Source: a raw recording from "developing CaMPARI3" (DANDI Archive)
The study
CaMPARI is a fluorescent calcium sensor that violet light converts permanently from green to red while calcium is high. It also dims reversibly on binding calcium, the opposite sign to GCaMP. The authors expressed CaMPARI1 and candidate variants in mice with viral vectors and compared them by two-photon imaging of the living visual cortex.

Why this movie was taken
It is one of many recordings made to compare variants. Mouse phpV14-3 (P60) carries CaMPARI1 variant 14, delivered by retro-orbital PHP.N virus. Imaging is at 950 nm, about 140 µm deep, during visual stimulation of unrecorded type and timing. Left: fluorescence; a calcium rise should darken a cell. Right: same area, dimming below each pixel's 85th percentile in noise units, shown white. The clip runs 0 to 59.6 s, 150 frames about 0.4 s apart, each averaging 12 raw frames, with smoothing in time and space, so fast events are blurred. It is a 172x172 px crop of a 512x512 field, and crop and excerpt were chosen using the authors' traces, so not a random sample. No scale; motion and bleaching are uncorrected. Faint flickering mottle is noise; movement, bleaching, stray light or vessel shadows can also show.

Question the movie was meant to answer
Does the sensor's fluorescence change during visual stimulation, and if so where and when?

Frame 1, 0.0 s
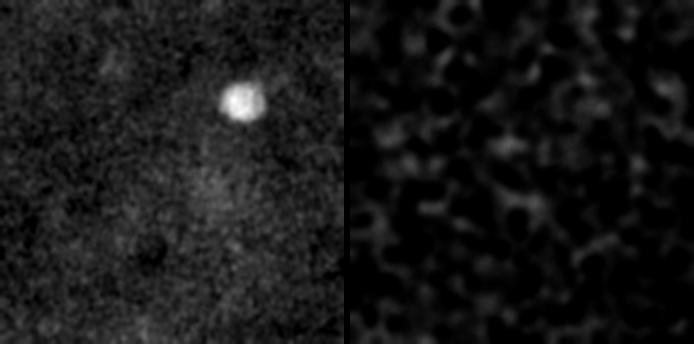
Cortical neurons in the upper layers, probably layer 2/3 at this depth, carry CaMPARI1 variant 14, delivered through the blood by a capsid that crosses into the brain. When a visual stimulus drives such a neuron to spike, voltage-gated channels admit calcium, which binds the sensor's calmodulin. Calmodulin then grips its target peptide and shifts the chromophore toward a dimmer state. As pumps and exchangers clear the calcium, fluorescence should recover, but slowly: purified CaMPARI1 releases calcium at about 0.29 per second, a time constant near 3.4 s (PMC6202339), so dimming can outlast the firing. Variant 14 may differ. Without violet light, the permanent conversion should not occur, so the test here is the reversible dimming.

Expression is very uneven. One compact, round soma is strongly fluorescent throughout, with no clear dark nucleus, so the sensor may fill the nucleus too; its cell type cannot be told from shape alone. A hazier patch nearby is probably a weak or out-of-focus cell, set in faint neuropil. A small dark spot could be an unlabelled soma or a vessel in cross-section.

The bright cell shows faint dimming over its soma, stronger than over most of the field. That only says it is dimmer here than in its own brightest moments of the clip, which slow drift could also produce. No calcium response can be claimed yet, and a single frame cannot establish the cell's true baseline.

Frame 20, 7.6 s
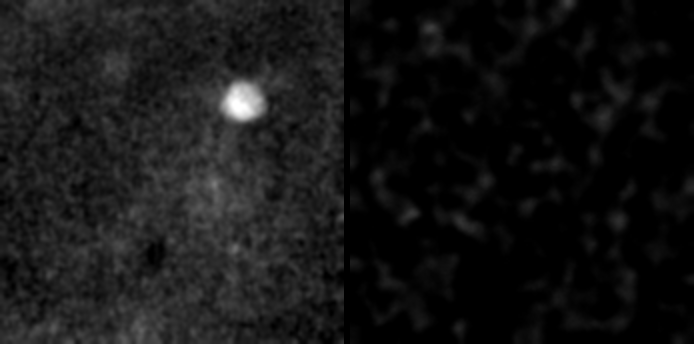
The bright neuron may have spent several seconds in a slightly calcium-raised state and then returned toward rest, but the evidence is weak. From about 1.2 to 5.2 s, a dimming patch keeps reappearing over its soma and is the strongest of its size in the field at most of those moments; it has faded by 6.4 to 7.6 s. The soma's own fluorescence dips by about 3% at 1.2 to 2.4 s and by about 2% at 3.6 to 4.0 s, then rises to about 3% above its starting level by 7.6 s. If the dips are real, brief firing probably kept some of the sensor calcium-bound.

Two observations argue for caution. The dips are little larger than the cell's frame-to-frame variation, and they ride on a slow brightening of the soma. The neuropil also dips slightly at 1.6 s, the haze with it, and dimming falls across the whole field by 7.6 s, so part of the change is shared by the tissue.

The hazier patch shows no dimming beyond what its brightness predicts from the tissue around it. With stimulus timing unknown, nothing here can be called a visual response.

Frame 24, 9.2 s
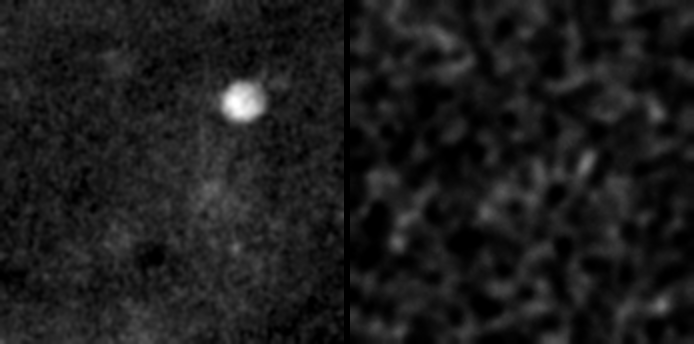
The tissue dims as a whole here, while the bright neuron gives no response. From about 8.4 s to 9.2 s, dimming strengthens across nearly the entire field, but the soma stays as bright as before, even slightly brighter, and its dimming does not stand out from its surroundings.

A weaker laser or a blood vessel widening above the field should dim the bright soma in proportion, so its constancy argues against both. A shared calcium rise in axons and dendrites, driven by visual input or brain state, could produce this: the better-labelled tissue loses somewhat more than the darkest tissue. In mouse visual cortex, neuropil calcium is strongly modulated and coherent over wide distances (PMC5519560). A drop in stray light reaching the detector remains possible, because the loss is almost even and would hardly show on so bright a cell.

Movement is a weaker explanation. The weak patch farther from the bright cell fades, but it faded as much between 1 and 4 s without such a dip, and the soma's centre barely moves. A short dimming streak below the soma persists from 8.8 to 9.2 s and marks no clear structure.

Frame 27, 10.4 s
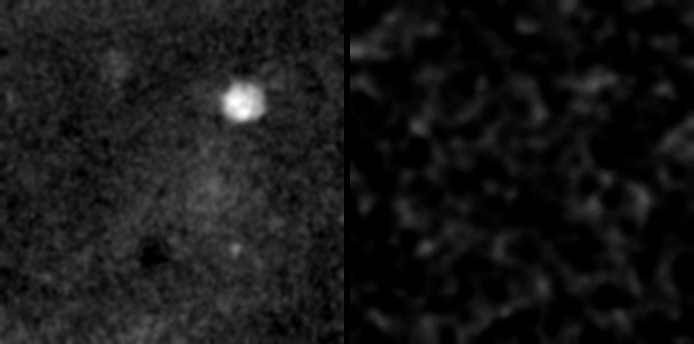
The tissue recovers from its shared dimming while the bright neuron still shows no calcium response of its own. The neuropil brightens and dimming falls across the field, most clearly between 9.6 and 10.4 s.

Calcium clearance from many axons and dendrites could restore the sensor's fluorescence, though a dip lasting little more than a second is brief for a sensor that usually releases calcium slowly. The return of a little stray light would fit the speed equally well. The weak patch far from the bright cell reappears and the dark spot becomes more distinct, so a small movement may contribute, but both structures vary this much without a shared dip, and the thin process below the soma does not change clearly.

The bright soma stays bright, within about 3% throughout. By 10.4 s, faint dimming lies along its upper margin rather than over the whole cell, as its centre shifts very slightly, which suits displacement better than calcium filling the soma. The streak below it also fades.

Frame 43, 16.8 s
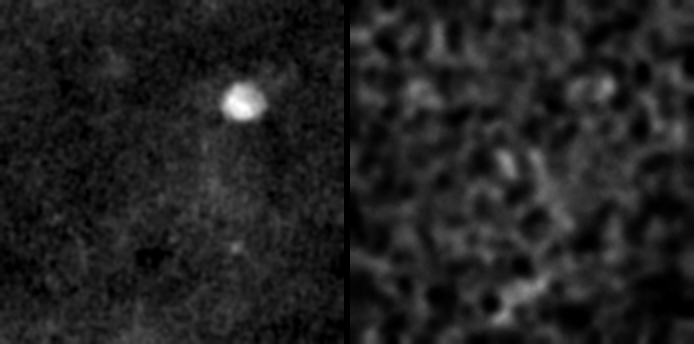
The neuropil holds near its bright state until about 15.6 s, then dims across nearly the whole field by 16.8 s, while the bright neuron still gives no distinct calcium response. Its soma stays within about 2% of its earlier level, with only modest dimming along the upper margin. The haze below it loses roughly twice as much fluorescence as the average tissue, about what its stronger label predicts, and a band near the dark spot also stands out.

A loss that grows with the amount of sensor suggests that the sensor itself is dimming, probably through a synchronous calcium rise in many axons and dendrites. A fall in stray light would take the same amount everywhere, and a weaker laser or a dilating vessel would also have dimmed the bright soma. Movement in depth could still fade the haze and sharpen the streaks around it, because neither matches a clearly identified cell.

Two shared dips do not establish a stimulus rhythm.

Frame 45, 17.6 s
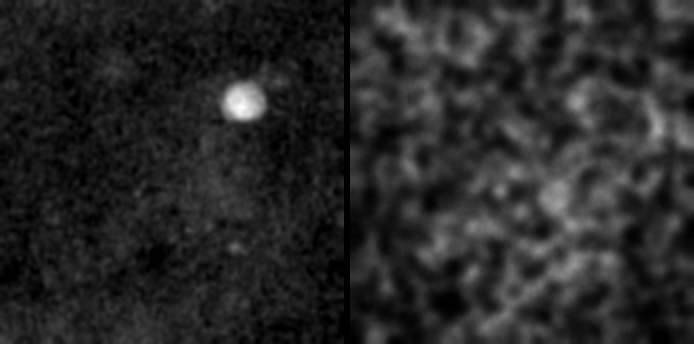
The shared dimming of the neuropil deepens and persists to 17.6 s, still largely without the bright neuron. The haze loses about twice as much fluorescence as the average tissue, and across the field the better-labelled regions lose more. Synchronous calcium entry into axons and dendrites would do this, and the haze may be dense neuropil or an out-of-focus cell taking part. Had the bright soma dimmed at the neuropil's rate, it would have lost roughly a fifth of its fluorescence; it loses about 3%. Shared loss of light is therefore a poor explanation.

The dimming around the soma lies along the margin, moving from the upper edge toward one side as the cell's centre shifts by a few hundredths of its width. Calcium filling the cell should darken the whole soma, so that rim is displacement.

Within the haze, a narrow diagonal streak at 17.2 s gives way to a rounder patch at 17.6 s, and the band near the dark spot becomes a longer, thinner line. These lines probably follow neurites or small vessels, and the rapid change of outline favours movement for them, though not for the broad loss beneath.

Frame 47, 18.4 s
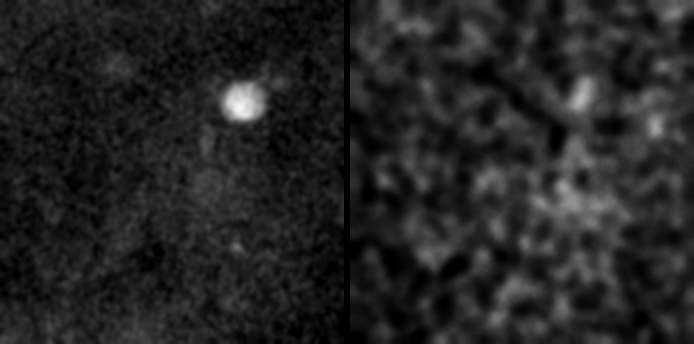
The neuropil recovers only slightly from its shared dimming, and the tissue shifts a little as it does so. The thin process beneath the bright soma comes clearly into view at 18.0 to 18.4 s, with a matching gap in the dimming map, and the soma's centre reaches its largest sideways offset of this episode at the same moment. Sharp lines appearing together within about 0.4 s fit movement better than calcium clearance.

The bright neuron now loses about 5% of its fluorescence, still far less than the surrounding labelled tissue in proportion. A compact dimming spot sits on one side of its soma at 18.0 and 18.4 s while the opposite side changes little, as the small shift would produce. A weak calcium rise could lie beneath it but cannot be separated yet.

The haze stays dim. The round patch breaks into a broader, irregular area, which argues against one compact cell responding, but the loss over the haze as a whole has not recovered, so a patch of active neuropil or an out-of-focus cell remains plausible. The long line near the dark spot disappears, so it did not mark lasting activity.

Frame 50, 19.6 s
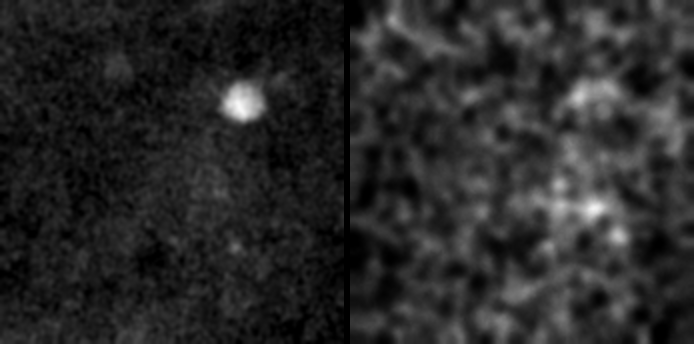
The labelled tissue stays dim, the haze most of all, and by 19.6 s the bright neuron begins to dim too. Over the haze the loss is again more than twice that of the average tissue and by now larger than its brightness alone predicts. A local calcium rise in dense neuropil or an out-of-focus cell probably accounts for the excess, although no sharp structure identifies the source. A compact spot at its edge strengthens by 19.2 s and holds at 19.6 s, the strongest part of this loss.

The tissue also shifts: the thin process beneath the soma fades from 18.8 to 19.6 s as the sideways offset of the soma reverses. Movement therefore contributes to the changing outlines, and a change of depth could take some light from the haze.

In the bright neuron, the side spot broadens into an arc along the upper margin, and the whole cell is now about 8% below its earlier level, with dimming reaching every part of the soma. That could be the first calcium entry of a response, or a displacement together with the shared dimming; one frame cannot decide.

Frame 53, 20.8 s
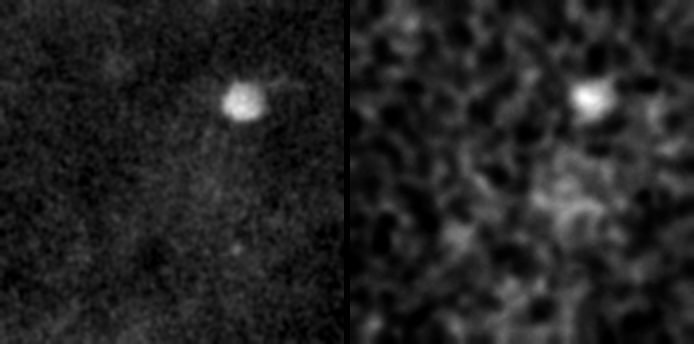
The bright neuron now gives its best candidate calcium response so far, and the haze reaches its deepest dimming with it. The arc along the soma's upper margin spreads over most of the cell by 20.0 s and strengthens by 20.4 s, when the soma has lost about 14% of its earlier fluorescence; it holds near 13% at 20.8 s. A burst of spikes could do this: calcium enters through voltage-gated channels, spreads through the cell body and binds enough sensor to dim it. The arc at 19.6 s was probably the onset. In another study, CaMPARI1 neurons in mouse visual cortex dimmed by a median of about 10% to their visual stimulus (PMC9871923), so the size is reasonable.

The average tissue starts to recover after 20.0 s while the soma stays dim, so a shared loss of light does not explain it. Sideways displacement is also too small: the cell's centre moves by only a few hundredths of its width. A change of depth could still contribute.

The haze takes a second step down at 19.6 to 20.4 s, in time with the soma, and exceeds what its brightness predicts. Its compact spot dissolves into this broad loss, which suits active neuropil or an out-of-focus cell better than a single neurite.

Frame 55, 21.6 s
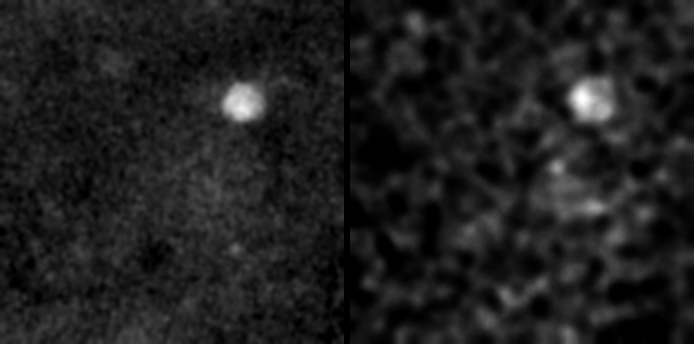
The bright neuron probably holds a raised calcium level through this interval, which strengthens the case for a real response. Its fluorescence stays about 12 to 13% down from 20.8 to 21.6 s, and dimming comes to fill nearly the whole round soma, including the lower edge that was spared before. Meanwhile the neuropil recovers, with dimming falling across most of the field. Continued firing would keep the sensor's calmodulin loaded, but slow release of calcium by the sensor would also hold the cell dim for a second or two after firing stopped.

The thin process beside the soma becomes fainter by 21.6 s, so the focus may drift, yet the soma keeps its outline and does not recover. That makes a focal shift a poorer explanation. It is not excluded, because dimming stays strongest on one side.

The haze begins to recover. Its broad dimming shrinks to a small spot and a short band, although the patch as a whole is still well below its earlier brightness. Its recovery starts while the bright soma is still dim, so the two are not simply one optical effect. Without stimulus timing, the visual cause remains unknown.

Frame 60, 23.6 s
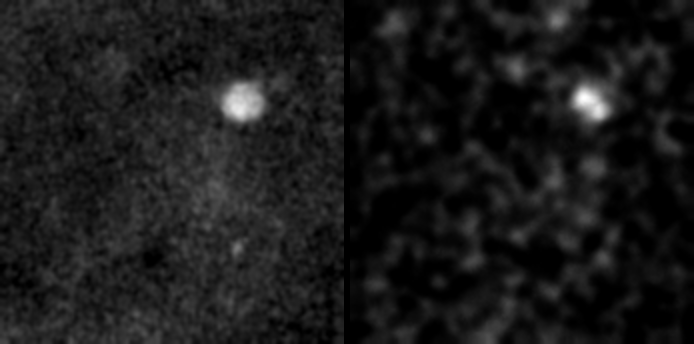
The bright neuron's sensor probably reaches its greatest calcium loading here and then begins to release it. Soma fluorescence falls further, to about 18% below its earlier level at 22.8 s, and has recovered to about 14% below by 23.6 s. Fresh calcium entry probably drove the deepening, because a sensor that was only unloading would brighten. Pumps and exchangers then outpace entry, and sensor molecules brighten as they release calcium.

The surrounding neuropil keeps recovering through this deepening, so a shared loss of light cannot explain the signal. The soma darkens by a similar fraction from its centre to its edge and its centre barely moves, so displacement cannot either. Movement does shape the detail: the notch on one side at 22.4 s and the two-lobed remnant look uneven for calcium diffusing through a soma, and the cell's outline blurs slightly at 23.6 s, so part of the apparent retreat from the margin may be optical.

The haze recovers most of its lost brightness along with the field, ahead of the soma. Whatever dimmed it was ending while the bright neuron's response was at its peak.

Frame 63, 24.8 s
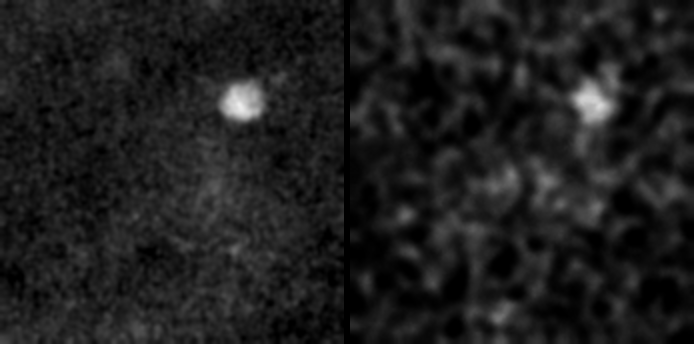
The bright neuron's dimming holds on a plateau. From 23.6 to 24.8 s its fluorescence stays about 13 to 14% below the earlier level, with no recovery larger than its usual variation, while the map changes from two lobes to a more even patch over the soma. Further low-rate firing could keep calcium entering. Slow unloading of the sensor alone should already be brightening the cell, so some calcium probably still reaches it, unless movement hides the recovery.

Movement is a real possibility here. The soma's outline blurs most at about 24.0 to 24.4 s and then sharpens, the dark spot loses contrast by 24.8 s, and the process beside the soma becomes clearer. Neuropil dimming also rises slightly from 24.4 s, which may be shared activity or the same shift.

Short extensions of dimming appear beside and below the soma. Calcium in proximal dendrites could produce them, but they match no clearly labelled process.

The haze dims in broken patches only as much as its brightness predicts from the field, so it gives no separate response in this interval.

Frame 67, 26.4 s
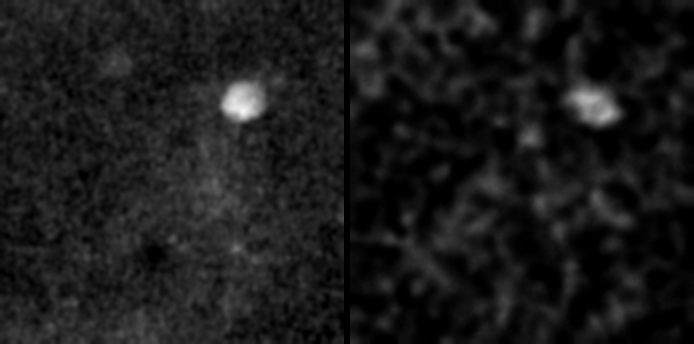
The bright neuron recovers by a clear step and then pauses. Its fluorescence rises from about 13% below its earlier level at 24.8 s to about 9% below at 25.2 to 25.6 s, as pumps and exchangers clear calcium and the sensor releases it. At 26.0 to 26.4 s it sits about 10% below. This apparent rebound is only 1 to 2%, no larger than the cell's usual variation, so it does not establish a second bout of firing, even though the dimming map brightens over the soma while the neuropil recovers.

Slow sensor unloading with a small wobble of the tissue explains the pause as well as a few extra spikes would. By 26.4 s the distant weak patch and the dark spot become more distinct, and the dimming narrows to a slanted band across the soma, as a shift would produce. The extensions beside and below the soma disappear, giving no support for dendritic calcium.

A small spot between the soma and the haze persists from 25.6 s, but no labelled structure there identifies it as an active neurite.

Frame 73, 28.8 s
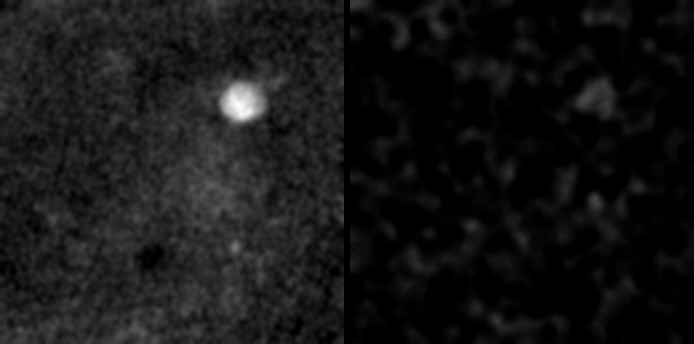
The bright neuron returns close to its earlier brightness, about nine seconds after its dimming began. Dimming over the soma drops quickly from 26.4 to 27.2 s, lingers at about 6 to 8% until 28.4 s, then fades to about 3% at 28.8 s. Pumps and exchangers removing calcium, followed by slow release from the sensor's calmodulin, would restore fluorescence in this way. Since the deepest point at 22.8 s the recovery has taken about six seconds, roughly two of the sensor's unbinding time constants if variant 14 resembles purified CaMPARI1 (3.4 s, PMC6202339). It therefore need not mean that firing continued.

The neuropil brightens too, and dimming falls across nearly the whole field, so part of this last recovery may be shared. The soma's signal does outlast most of its surroundings, so some residual calcium-bound sensor is plausible. The distant weak patch grows less distinct, so focus may also shift.

The spot between the soma and the haze is gone by 27.6 s. Another small spot at the edge of the haze persists, but matches no clear labelled structure. The haze brightens with the field and shows no separate response here.

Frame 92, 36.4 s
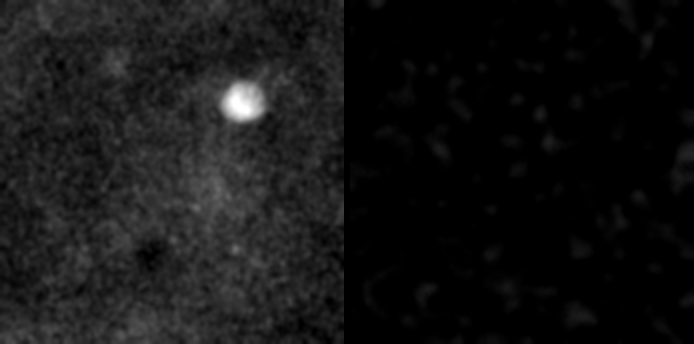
The bright neuron settles into a quiet, probably calcium-low state and stays there. The remnant of dimming over its soma fades gradually through 30.0 and 31.2 s, leaves only scraps near the margin at 32.8 and 34.0 s, and is gone by 35.2 s, while the soma stays bright. Pumps and exchangers finishing calcium clearance, and the sensor slowly releasing what it still holds, would produce such a tail. The neuropil also reaches its least-dimmed state so far, so part of this slow brightening is shared. Bleaching would push fluorescence the other way.

This calm tests the earlier response. The dark spot still changes outline repeatedly, suggesting continued small movements, yet the soma no longer dims. That favours calcium for the 20 to 28 s episode; sideways displacement was too small to cause it, although a movement in depth cannot be fully excluded.

The spot at the edge of the haze outlasts most of the surrounding dimming, to 31.2 s, then fades by 32.8 s. It could be a small active neurite, but no labelled structure confirms it. The haze as a whole is back at its usual brightness by about 30 s and gives no new response.

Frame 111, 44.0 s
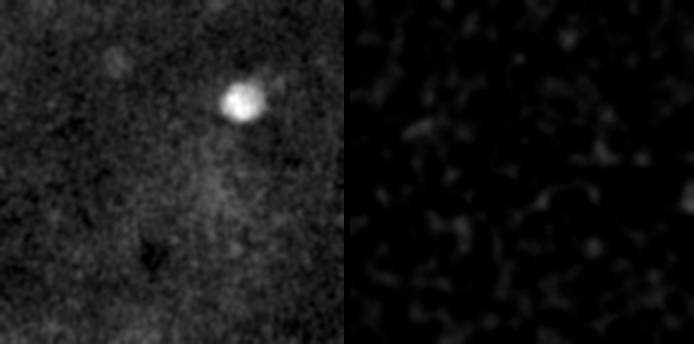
The bright neuron stays quiet and probably calcium-low, while the surrounding tissue goes through a weak shared dimming. Dimming stays near its minimum until 38.8 s, rises across most of the field from about 40 s, is deepest near 41.2 s and partly recedes by 44.0 s, yet the soma stays bright and no patch fills it. The spot below the soma at 41.6 s lies outside the cell and matches no labelled structure.

Weak calcium activity in many axons and dendrites could dim the neuropil this way, as could a little less stray light. A weaker laser should have dimmed the bright soma as well, and it did not. Bleaching alone would not reverse.

Tissue movement probably continues: the distant weak patch fades and returns, becoming rounder by 44.0 s, perhaps a weakly expressing soma coming into focus. Because neither these shifts nor the shared dip dims the bright soma, a cell-specific calcium rise at 20 to 28 s gains support. The haze shows no lasting response and here loses no more than the tissue around it.

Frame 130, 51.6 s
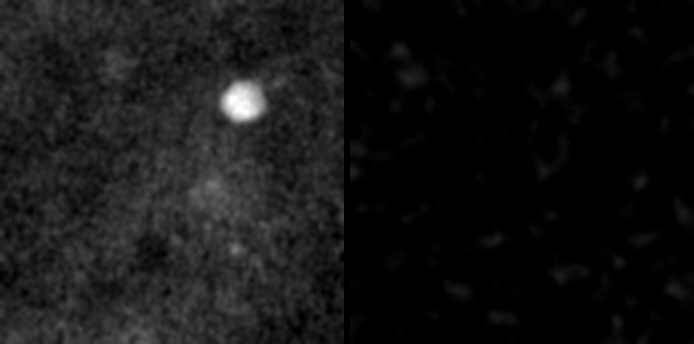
The bright neuron stays near its calcium-low state, with no sign of a second response. No dimming patch forms over its soma at any point from 44.0 to 51.6 s; instead the cell brightens slowly by about 4%. Any spikes it fires here are probably too few to load enough sensor for a visible change. The slow brightening could mean that the sensor, which binds calcium tightly at rest in CaMPARI1 (dissociation constant about 135 nM, PMC6202339), carries slightly less calcium than before, but a slow drift in focus could do the same.

The neuropil recovers from its weak shared dip by about 48.0 s and then stays near its least-dimmed state. Less synchronous activity in axons and dendrites could allow this, but so could drift in focus or light. Because the tissue is near its brightest this late, bleaching is not the dominant slow change.

Small movements probably continue: the dark spot blurs by 51.6 s. The soma again stays bright through them, which modestly supports calcium for the 20 to 28 s episode. That response has not recurred, so nothing ties it to a repeating stimulus.

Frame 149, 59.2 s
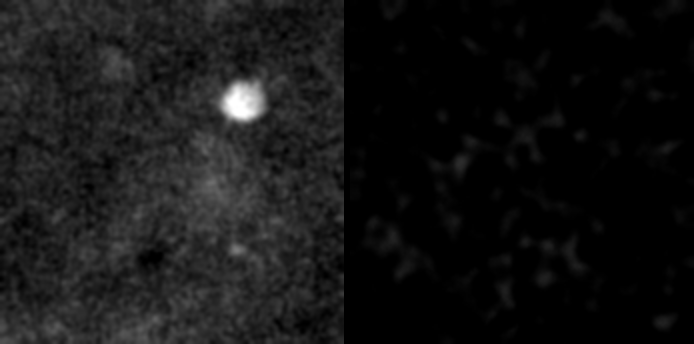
The bright neuron ends the movie quiet and probably calcium-low. From 51.6 to 59.2 s its soma stays bright and no dimming patch fills it, so any firing loads too little sensor to show. The neuropil also stays near its brightest. A slight rise in mottle at 59.2 s lies between the soma, the haze and the dark spot, too weak and scattered to indicate active neurites.

The dark spot tightens at about 54 s, loosens near 57 s and tightens again, which suggests the tissue still moves slightly, again without dimming the soma.

Over the whole minute, the clearest response is this neuron's single dimming from about 20 to 28 s, deepest at 18% near 22.8 s, probably calcium from a bout of firing; sideways displacement was too small to cause it, though a change of depth remains possible. The haze gave a second candidate, dimming with the neuropil from about 16.4 s and most strongly near 20.4 s. One unrepeated event without stimulus timing cannot be called visual, and the quiet last half-minute could mean either an unresponsive cell or no effective stimulus.

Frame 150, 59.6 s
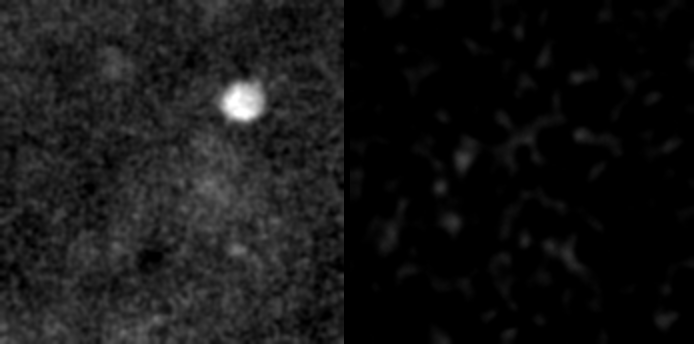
The bright neuron shows no visible change in the last 0.4 s and is still probably calcium-low. Its soma stays bright and no dimming patch fills it. A faint streak passes just beneath its lower margin, but it lies outside the cell body and matches no labelled process, so it is not evidence of calcium entering a dendrite.

Around the haze and the dark spot, a few specks of dimming strengthen slightly while others fade. Small active neurites could do this, but the specks are weak, scattered and no larger than the usual flicker, so noise is likelier. The haze itself does not respond.

This leaves the earlier conclusion unchanged: the 20 to 28 s dimming remains the clearest candidate for a cell's calcium response, with the haze's loss a few seconds earlier the next best. Neither recurred before the recording ended, and without stimulus timing neither can be assigned to vision.

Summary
Cortical neurons carry CaMPARI1 variant 14. Firing should admit calcium, which loads the sensor's calmodulin and dims its chromophore until calcium is cleared and the sensor lets go of it. One strongly labelled neuron dominates the field, beside a hazier patch and faint neuropil.

The neuropil dims briefly at 8.4 to 9.6 s, then more deeply from about 16.4 s, lowest between 17 and 20 s and recovered by about 30 s. In the second episode better-labelled tissue loses more, and the haze loses two to three times the average, deepest near 20.4 s. The bright soma loses only 3 to 5% until 19.2 s, so a weaker laser or vessel shadow cannot explain it. Synchronous calcium in axons and dendrites probably can, with some help from tissue movement.

From about 19.6 s dimming spreads over the bright soma. It reaches 14% by 20.4 s and 18% at 22.8 s while the neuropil recovers, holds near 14% to 24.8 s and is almost gone by 29 s. The cell's centre moves by less than a twentieth of its width, too little to cause this. The soma then stays bright, slowly ending about 6% above its earlier level, and the neuropil shows one weak dip near 41.2 s.

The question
The movie answers partly. Fluorescence does change: the bright soma dims from about 20 to 28 s, most clearly at 22.0 to 23.2 s, against quiet frames such as 36.4 and 59.6 s. At 17.6 s the tissue dims around a nearly spared soma, whereas at 22.8 s the soma dims while the tissue recovers. That contrast argues for a cell-specific calcium rise, though a change of depth is not fully excluded. The haze and neuropil are a second candidate, earlier and less localised. In another recording from this mouse, 20 µm deeper, several cells dim together for several seconds, so events of this length are not unusual here. Without stimulus timing, the movie cannot show that vision caused any change. A single response does not rule vision out: a related study cycled gratings through eight directions (PMC9871923), and a direction-selective cell shown such a sequence might respond only about once a minute.

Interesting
1. The soma's recovery takes about six seconds. Purified CaMPARI1 releases calcium with a time constant near 3.4 s (PMC6202339), so the tail may be the sensor's rather than the neuron's, and the small wobble at 26 s is within noise. I am fairly confident in the event, but not in how long firing lasted. Simultaneous electrical recording would separate these.

2. The haze and neuropil begin dimming about three seconds before the bright soma, and the haze deepens again as the soma starts. The neuron may join a local population event late; neuropil in mouse visual cortex is coherent over wide distances (PMC5519560). Movement in depth could mimic part of it. Confidence is moderate for the dimming, low for the sequence. A calcium-insensitive marker and several depths would test it.

3. The bright cell shows no clear dark nucleus. The sensor may have entered it through high expression; nuclear accumulation of GCaMP accompanies disturbed calcium signalling and cell damage (PMC5904127), and CaMPARI also contains calmodulin. Confidence is low, because out-of-focus light could hide a nucleus. A depth stack with a nuclear stain, and a comparison with dimmer cells, would test this.

